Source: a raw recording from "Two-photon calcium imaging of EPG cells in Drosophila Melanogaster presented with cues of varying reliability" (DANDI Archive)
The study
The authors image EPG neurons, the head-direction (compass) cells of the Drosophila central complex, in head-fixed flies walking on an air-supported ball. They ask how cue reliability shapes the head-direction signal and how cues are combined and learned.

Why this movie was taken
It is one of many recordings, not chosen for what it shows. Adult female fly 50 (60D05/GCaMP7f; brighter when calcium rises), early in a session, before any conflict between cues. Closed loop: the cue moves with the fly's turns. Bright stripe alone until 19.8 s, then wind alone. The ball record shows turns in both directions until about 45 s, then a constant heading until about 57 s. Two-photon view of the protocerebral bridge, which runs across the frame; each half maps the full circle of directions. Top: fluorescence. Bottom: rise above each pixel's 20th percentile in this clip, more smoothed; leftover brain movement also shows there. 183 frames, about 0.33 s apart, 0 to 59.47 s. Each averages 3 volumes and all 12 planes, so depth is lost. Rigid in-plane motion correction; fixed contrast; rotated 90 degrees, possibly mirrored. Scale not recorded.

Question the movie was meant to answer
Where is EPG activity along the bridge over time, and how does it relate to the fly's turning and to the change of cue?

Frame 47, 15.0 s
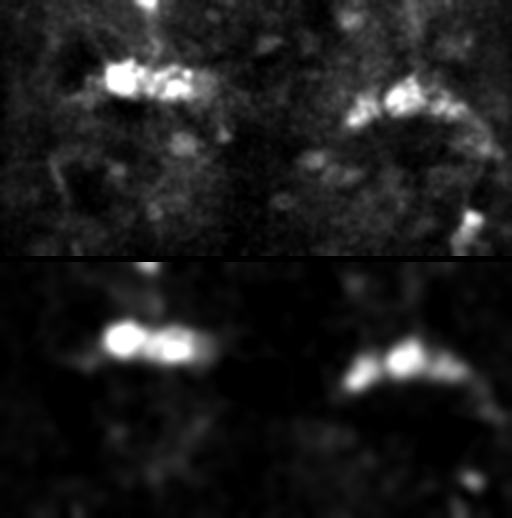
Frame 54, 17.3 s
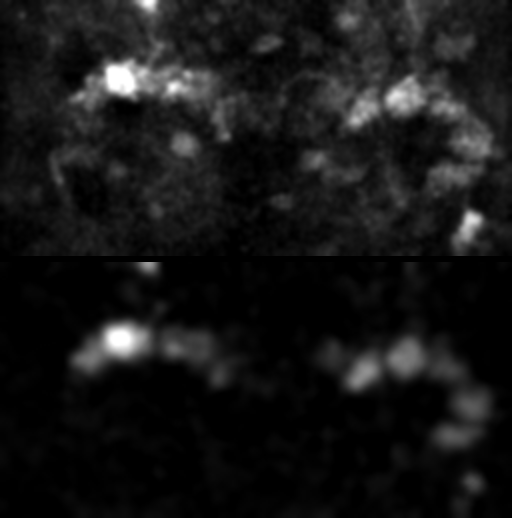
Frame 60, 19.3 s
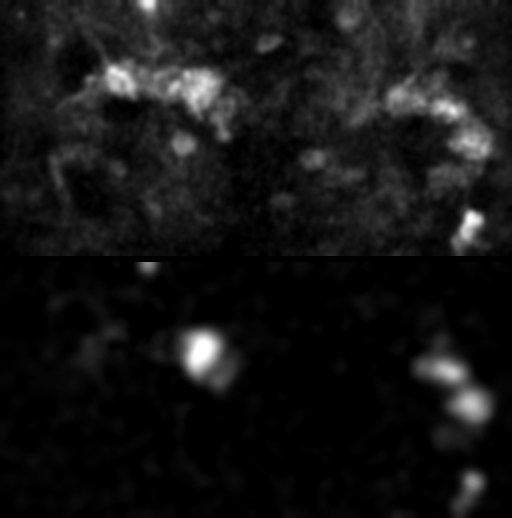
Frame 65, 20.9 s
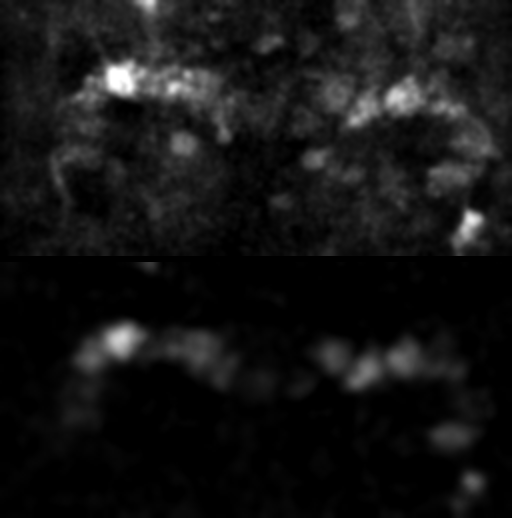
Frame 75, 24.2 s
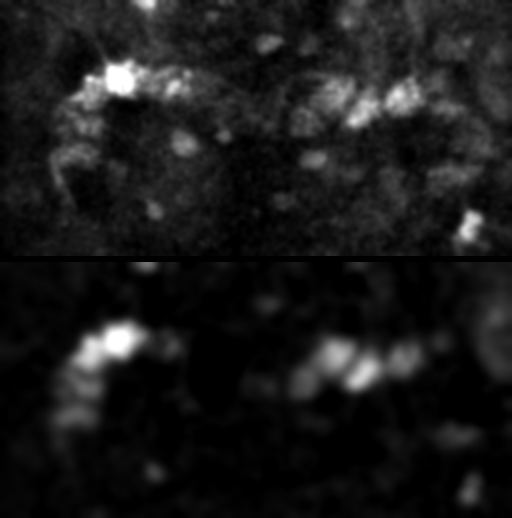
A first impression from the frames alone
Two competing EPG sites share activity, then one wins within a frame under the stripe. Seen: at 18.6 s the upper bend still leads while calcium builds nearer the midline. By 19.3 s only the new site is active in both halves. Earlier measurements in the notes put the step at about a third of the circle, against the direction expected from the recorded turn, and ending near the bump-heading relation held before 15 s. Inference: this looks like a jump between attractor states that corrected a compass slip, rather than a PEN-driven sweep. Coexisting sites followed by abrupt silencing of the loser suggest winner-take-all inhibition. Slow GCaMP7f decay adds overlap but cannot create the new site.

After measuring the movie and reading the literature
Fly's compass signal briefly snaps back
In one fly, once, the internal compass had slipped almost opposite to its earlier alignment and then returned to it for about a second, with two active spots coexisting during the change, before slipping again around the time its visual landmark was switched off; why is not known.

One event, in 1 of 5 flies measured. The tests that would settle its mechanism could not be run: the 9 Hz volumes are averaged in threes, and the ball record given is sampled every 1.5 s.

EPG neurons carry the fly's sense of direction as one bump, repeated in each half of the bridge. For 14 s under the stripe the bump keeps a relation of -131 deg to heading, spread 15 deg. It then slips, still under the stripe, and in frames 54-58 is 153-176 deg off.

The reported switch follows. In frames 58-59 an old and a new site are both active in both halves; in frames 60-62 only the new one is. Non-bridge structures hold still. The take-over lasts about 0.65 s, not one frame, and spans about 160 deg, not a third of the circle. Frames 60-62 lie 2-12 deg from the early alignment; with a 0.5 s lag 8-23 deg, with 1 s 22-37 deg. The recorded turn is too small and of the wrong sign for the short arc.

The first reader missed the ending. At 20.26 s, just after the stripe went off at 19.8 s, activity is broad, and in frames 67-73 the bump is 148-172 deg off again. I tested whether stripe removal does this: only 1 of 3 stripe-to-wind movies shows it, and this movie has 21 frames with comparably weak vectors. The timing may be coincidence.

Could processing have made it? Projection over planes and motion correction could not create matching new sites in both halves. Averaging three volumes, with slow calcium decay, could turn a fast sweep into two coexisting sites: a simulated 0.3-0.45 s sweep fits as well as a jump (R2 .51-.59 against .48-.55). So neither a jump nor competition is shown. The excerpt of one minute from an hour also prevents estimating how often it happens.

Cause is open. A return of three frames within 25 deg occurs in 3 of 71 confident windows, which favours a genuine reset; but the other two come under wind with the fly still, and single frames return 16% of the time. Inhibition was not tested.

Other flies: 0 of 4 measurable movies repeat it. Fly 55 shifted about 100 deg with almost no turn, but gradually; its two-peaked episode ended between the peaks.

In the passages read, the source paper does not describe such events and discards poor single-bump fits. Cue-driven resets of this compass are known (PMC5440168), as are mouse resets and model jumps. What is left is a single natural example.

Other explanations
(a) Very fast sweep through the middle glomeruli, about 30%. Against jump: single-bump forward model with calcium decay and 0.33 s averaging gives jump R2 .48-.55, short-arc sweep of 0.3-0.45 s .51-.59, so the sweep is equal or slightly better; long-arc sweeps of 0.8-1 s .11-.39. A free mixture of f57 and f60 gives .72 and .83 for f58-59 but with more freedom, and leaves a positive residue at the middle (+.10, +.08). This can be the shape of a reset too, so (a) concerns how it moved, not why.
(b) Spontaneous instability that landed on the old alignment by chance, about 20%. For: offset wanders through the rest of the clip. Against: only 3 of 71 three-frame windows return.
(c) Unrecorded turn or heading-clock error, about 5%. Against: the wrong position lasted about 1 s across the 18.0 s sample; heading sign and time shifts do not remove it.
(d) Motion, focus or display, under 2%.
(e) One driven bump with calcium decaying at the old site gives two sites for a frame or two without competition; not excluded, so winner-take-all is not shown.

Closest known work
Nearest opened: PMC5440168 (passages): states that cue jumps can reset the EPG bump and that the circuit enforces a unique bump, citing Seelig & Jayaraman 2015 and Kim et al. 2017 (neither opened). Same: landmark reset, one bump. Differs: imposed cue jump. PMC7419142 (passages): fly-like model jumps to a new stimulus without intervening neurons becoming maximally active; locust-like model moves gradually. Same: profile. Differs: simulation, imposed change. PMC10060160 (passages): mouse head-direction network resets after a 90 deg cue shift and drifts more in the dark. Differs: mouse, imposed shift. PMC12321575 (passages): same dataset, imposed 120 deg shifts. PMC13450861 (passages): model with rapid visual reset. PMC9584540: abstract only. Left as new: one unprompted slip and return in an unshifted closed loop, a natural example rather than a new phenomenon.

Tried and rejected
Motion/focus artefact (rejected). Heading sign flip and time shifts of +/-3 s (sign -1, lag 0.5-1 s fits best; lag does not remove the mismatch). Jump versus sweep model (unresolved below about 0.5 s). Link of the relapse to stripe removal as a general effect (1 of 3, dropped). Automatic phase map replaced by hand-traced paths. Large steps and two-peak frames in four other flies: no match. The folded two-peak detector flags f59 (.35) but not f58 (.07), and also flags f56 (.30) and f114-117 (up to .58) in this movie, so two-peak frames are not unique to this event.

